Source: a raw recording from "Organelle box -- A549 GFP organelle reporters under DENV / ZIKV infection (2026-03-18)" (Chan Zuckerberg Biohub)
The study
Live human lung adenocarcinoma cells (A549), each well carrying one GFP-tagged organelle marker (MAP4, TOMM70, VPS35, ATG101, ATP1B3 or RAB11A), were imaged in 3D on a spinning-disk confocal in two uninfected wells, one Dengue-virus well and one Zika-virus well. The collection allows organelle markers and cell shape to be compared across conditions over time.

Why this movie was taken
It is one uninfected control field (well B5) out of 16 for this marker, for comparison with the Dengue and Zika fields; it was not chosen for any event. Left: GFP-tagged ATP1B3, a plasma-membrane marker, as a maximum projection that may not span the cells' full depth. Right: label-free phase, one plane. Four frames, at 0, 6, 12 and 18 h after the first; filming began a few hours after virus was added to the infected wells. 0.353 µm per pixel. Fluorescence is shown with gamma 0.7 and fixed contrast; the brightest parts can saturate. Bleaching, drift and focus are uncorrected. Cells can move, divide or detach unseen between frames.

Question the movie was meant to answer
Without virus, what do the distribution and brightness of the ATP1B3 signal, and the shape, number and arrangement of the cells, look like over 18 h, and does anything change?

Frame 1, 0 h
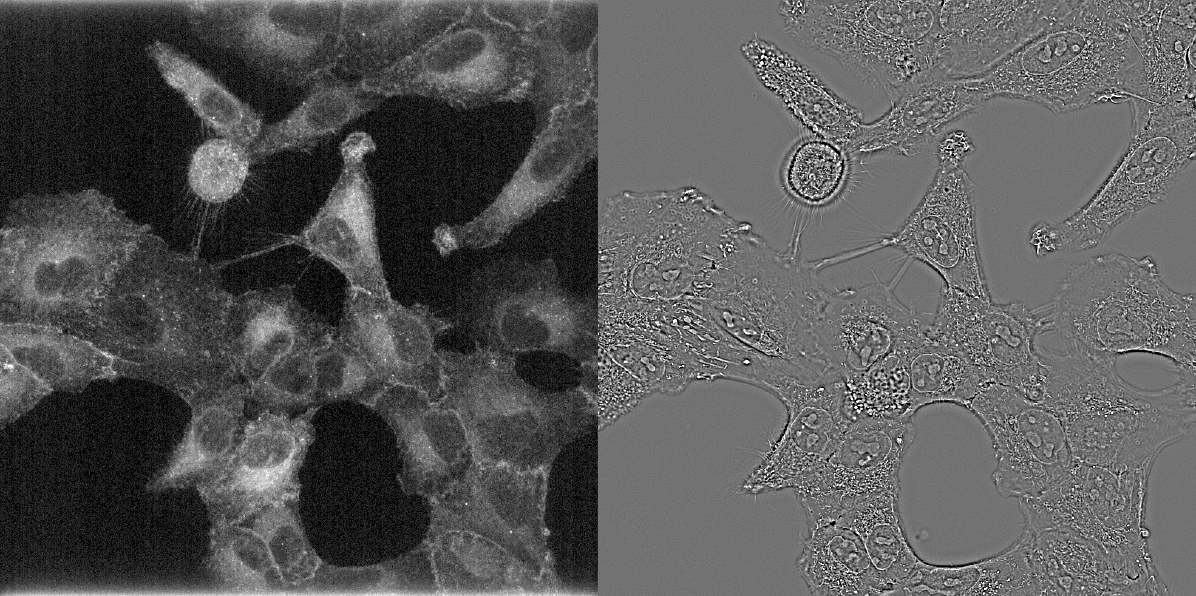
These A549 cells, from a lung adenocarcinoma, form a patchy epithelial sheet. ATP1B3 is the β3 subunit of the Na,K-ATPase. From other work, β subunits pair with the catalytic α subunit in the ER and help it fold and reach the plasma membrane, where the pump exports three Na⁺ for two K⁺ per ATP, sustaining ion gradients and cell volume. Flaviviruses remodel ER membranes, so Dengue or Zika could disturb this route or cell shape; this uninfected field shows what changes without them.

The sheet is subconfluent, with spread, flattened cells around open gaps. ATP1B3 lines many cell–cell contacts, where two membranes lie side by side, and also fills a hazy perinuclear zone and faint nuclear rims, probably pump in the ER and Golgi, while nuclei stay dark. Scattered puncta may be endosomes or transport carriers. Two elongated cells end in crumpled, ATP1B3-rich tips, probably ruffling or retracting membrane; the triangular one also keeps thin tethers across the gap. One cell has rounded up, trailing fine retraction fibres: probably entering mitosis, although early detachment could look similar, and its brightness partly reflects thickness under projection. Most cells look well attached, with clear nucleoli.

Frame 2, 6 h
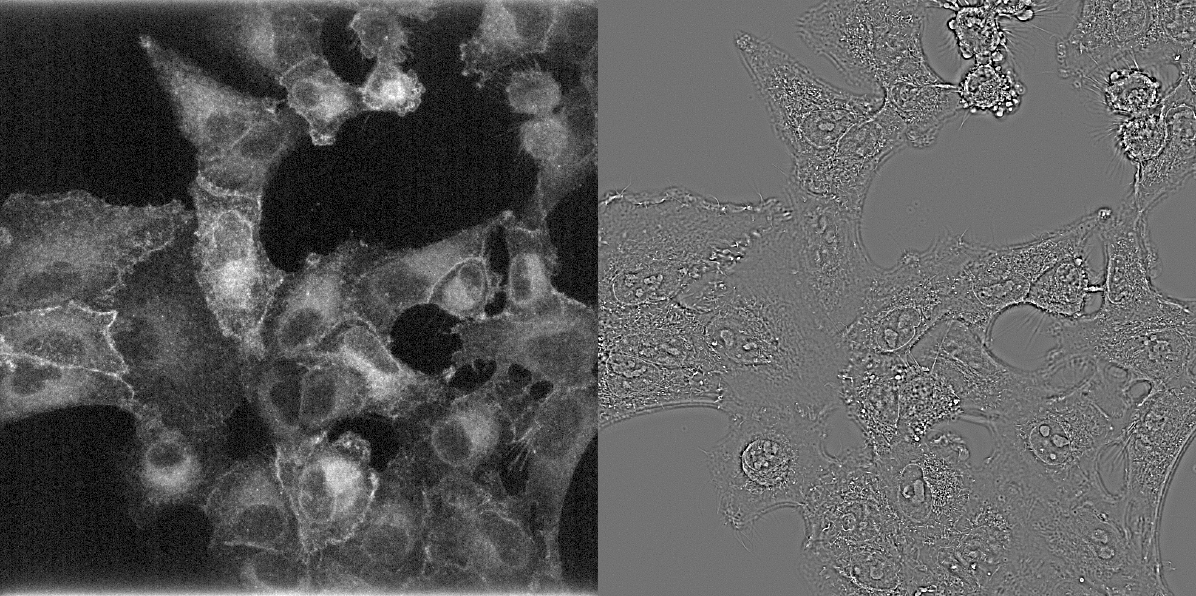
Over six hours the uninfected sheet has rearranged itself by migration and spreading, and cells now cover roughly 64% of the field, up from about 55%. Cells have mostly covered the large lower gap. The triangular cell has left its place, with its crumpled tip and tethers, so the upper opening is now one unbroken space there, though smaller overall (about 4,400 µm², from about 6,200 µm²). Small new gaps crossed by thin fibres have appeared on the right, so cells are trading contacts as well as closing space.

The single rounded cell is gone and flattened neighbours with adjacent nuclei lie nearby. This fits division and respreading, but six hours is too long to confirm identity. Other cells have rounded near the top: a blebby, ATP1B3-bright cluster and a touching pair that also blebs and holds fine fibres. The pair could be recent daughters, since in other cells blebs form at the poles during anaphase (PMC8065111); stress or early death could also cause blebbing, especially in the cluster.

ATP1B3 now outlines several contacts and overlapping edges more sharply, and some cells hold a compact pool beside the nucleus, probably Golgi. Maturing contacts could explain this, as could focus or thickness.

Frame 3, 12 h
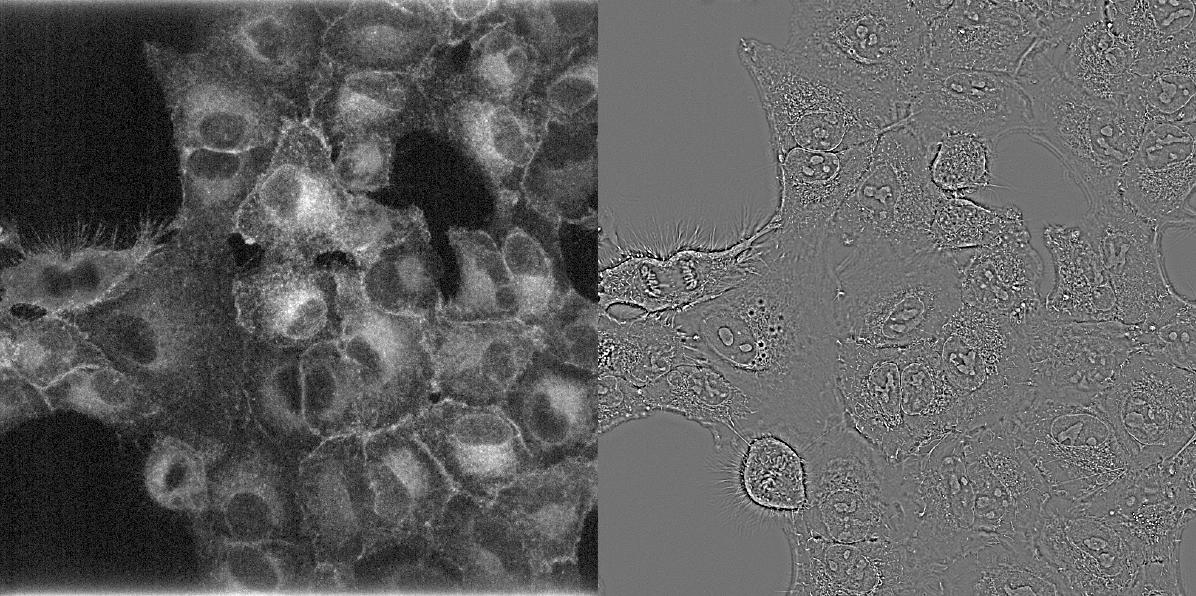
The uninfected sheet keeps becoming more continuous by migration, spreading and division. One cell at the left edge is in anaphase: two parallel combs of chromosome arms lie about 15 µm apart inside paired ATP1B3-poor zones, with a shallow notch in the margin between them. It divides while still elongated, bristling with ATP1B3-positive retraction fibres, membrane strands left attached as a cell draws in; its narrower band has replaced the broad margin there. A second cell, beside the lower-left gap, has rounded with fine fibres around a central ATP1B3-poor zone holding short bars, probably condensed chromosomes.

Flat cells now fill most of the upper opening, down to about 1,100 µm², and the fibre-crossed holes on the right have closed. The blebby cluster and rounded pair are gone from their places, where spread, nucleolated cells lie; two compact, granular cells sit beside the shrunken opening. This weakens the case for widespread death and favours respreading, although unseen detachment and replacement remain possible.

ATP1B3 still marks contacts, nuclear rims and perinuclear pools. Pool brightness varies among neighbours, probably through expression and thickness, so uneven signal needs no virus. A broad, ATP1B3-dim cell, probably the one here earlier, now shows dark perinuclear vesicles or droplets not visible at 6 h, either new or newly in focus.

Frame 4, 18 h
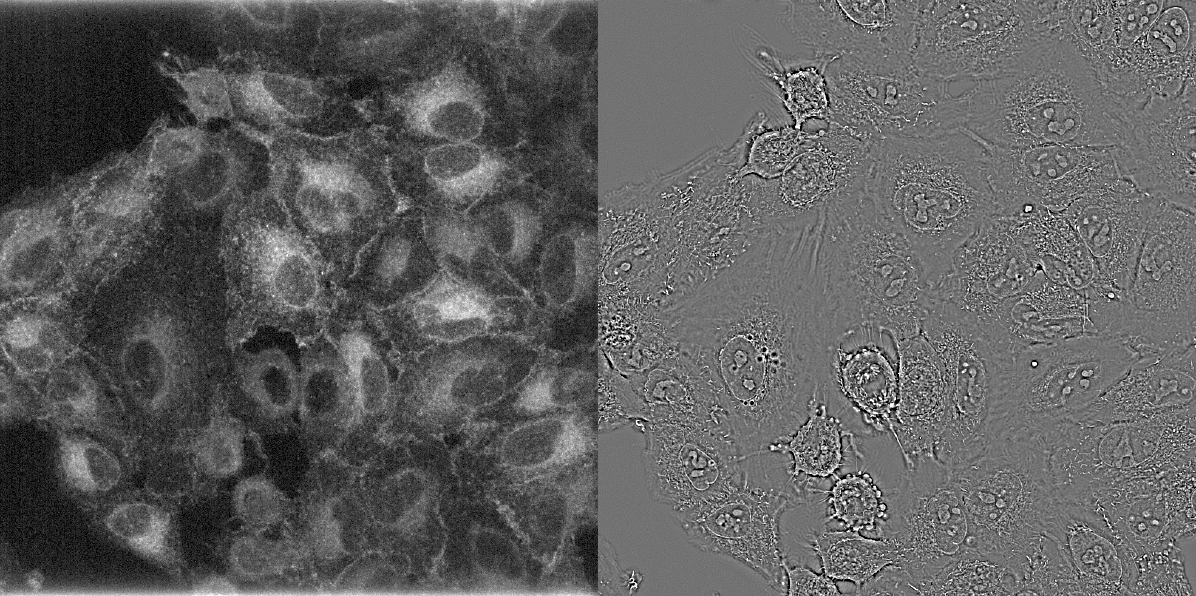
The uninfected sheet closes its upper gap completely as bordering cells spread and meet, and ATP1B3 now marks thin, broken contact lines across it. Cells also partly fill the bay above the left margin, replacing the fibre-fringed edge, and take up about half of the lower-left space, so roughly 85% of the field is now covered, up from about 77%. Yet new holes have opened in the lower centre. One bordering cell is in anaphase, with two textured chromosome bars about 10 µm apart across a clear central zone, so drawing-in for division probably helped open the hole beside it. Nearby compact, rough-edged cells, one blebbing, could be dividing, contracting or damaged. At the upper-left margin another compact cell has drawn in and left trailing strands. A broad, ATP1B3-dim cell keeps its cluster of perinuclear vesicles or droplets.

The rounded cell is gone, and flat cells occupy that edge. The left-edge cell in anaphase is no longer recognisable, as expected if its daughters have respread. At upper right, two nuclei abut with ATP1B3 pools facing opposite ways, as sister cells often lie.

ATP1B3 keeps its distribution: contacts, nuclear rims and perinuclear pools. Rounding, shifting gaps and uneven brightness therefore occur without virus; a blurred upper-right region probably reflects focus.

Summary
These uninfected A549 cells behave as a loosely joined epithelial sheet that migrates, spreads and divides while supplying Na,K-ATPase to its surface. From other work, the β subunit folds with the catalytic subunit in the ER, and only assembled pumps move on to the Golgi and plasma membrane (PMC8192048), where they maintain ion gradients and volume. ATP1B3 marks both ends of this route throughout: contacts and free edges, plus perinuclear haze, compact pools and nuclear rims. At 0 h, cells surround wide gaps, and one has rounded up. By 6 h the large lower gap is mostly covered, contacts look sharper, and other cells have rounded or blebbed near the top. By 12 h the upper opening is about a quarter of its 6 h size; one cell is in anaphase, and another has rounded, probably in mitosis. By 18 h that opening has closed, but new lower-centre holes lie beside a second anaphase cell and compact, rough-edged neighbours. The sheet therefore fills in while contacts keep breaking and re-forming.

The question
Partly answered. Without virus, ATP1B3 keeps the same overall distribution in all four frames, and its brightness varies strongly between neighbours. Median signal over cell-covered area stays within about 15% with no steady trend, a range that focus, thickness, bleaching and newly covered thin margins could explain; blur at upper right affects 18 h. Arrangement clearly changes: cells cover roughly 55, 64, 77 and 85% of the field at successive frames, and nuclei in view rise from about 28 to about 42 by eye, through division, which is seen directly, and perhaps immigration. Cover also rises in two other uninfected fields, one from another well. Most cells stay spread, while a few are rounded or compact at every time point. Six-hour gaps prevent tracking, and these fields cannot define the normal range or any viral effect.

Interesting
1. At 12 h, a left-edge cell is in anaphase while still elongated and fringed with retraction fibres, its chromosomes separating along its long axis. Full rounding is the usual course, so adhesion may have persisted, or the cell may already be re-elongating. Anaphase is clear; unusual shape control is speculative. A DNA dye, five-minute imaging and integrin or myosin perturbation would test this.

2. A broad, ATP1B3-dim cell has dark perinuclear vesicles or droplets at 12 and 18 h but none visible at 0 or 6 h in what is probably the same cell. They may have formed in between, or come into focus. They look darker than the cytoplasm while dense nucleoli look bright, which favours watery vacuoles or swollen endosomes over lipid droplets, although focus can reverse this contrast. Lamellar bodies are also possible, but A549 cells form multilamellar bodies mainly in long-term culture (PMC5085087). Neutral-lipid, lysosome and fluid-uptake dyes with a focus series, plus ABCA3 staining, would help.

3. Perinuclear ATP1B3 stays bright in many cells even after the sheet fills in. If the pools are Golgi, they should hold assembled pumps, perhaps a regulated reserve; if ER, tagged subunit may be waiting for α partners. The pools are clear; their cause is uncertain. Golgi and ER markers, surface biotinylation, α1 co-expression and photobleaching recovery could separate these.

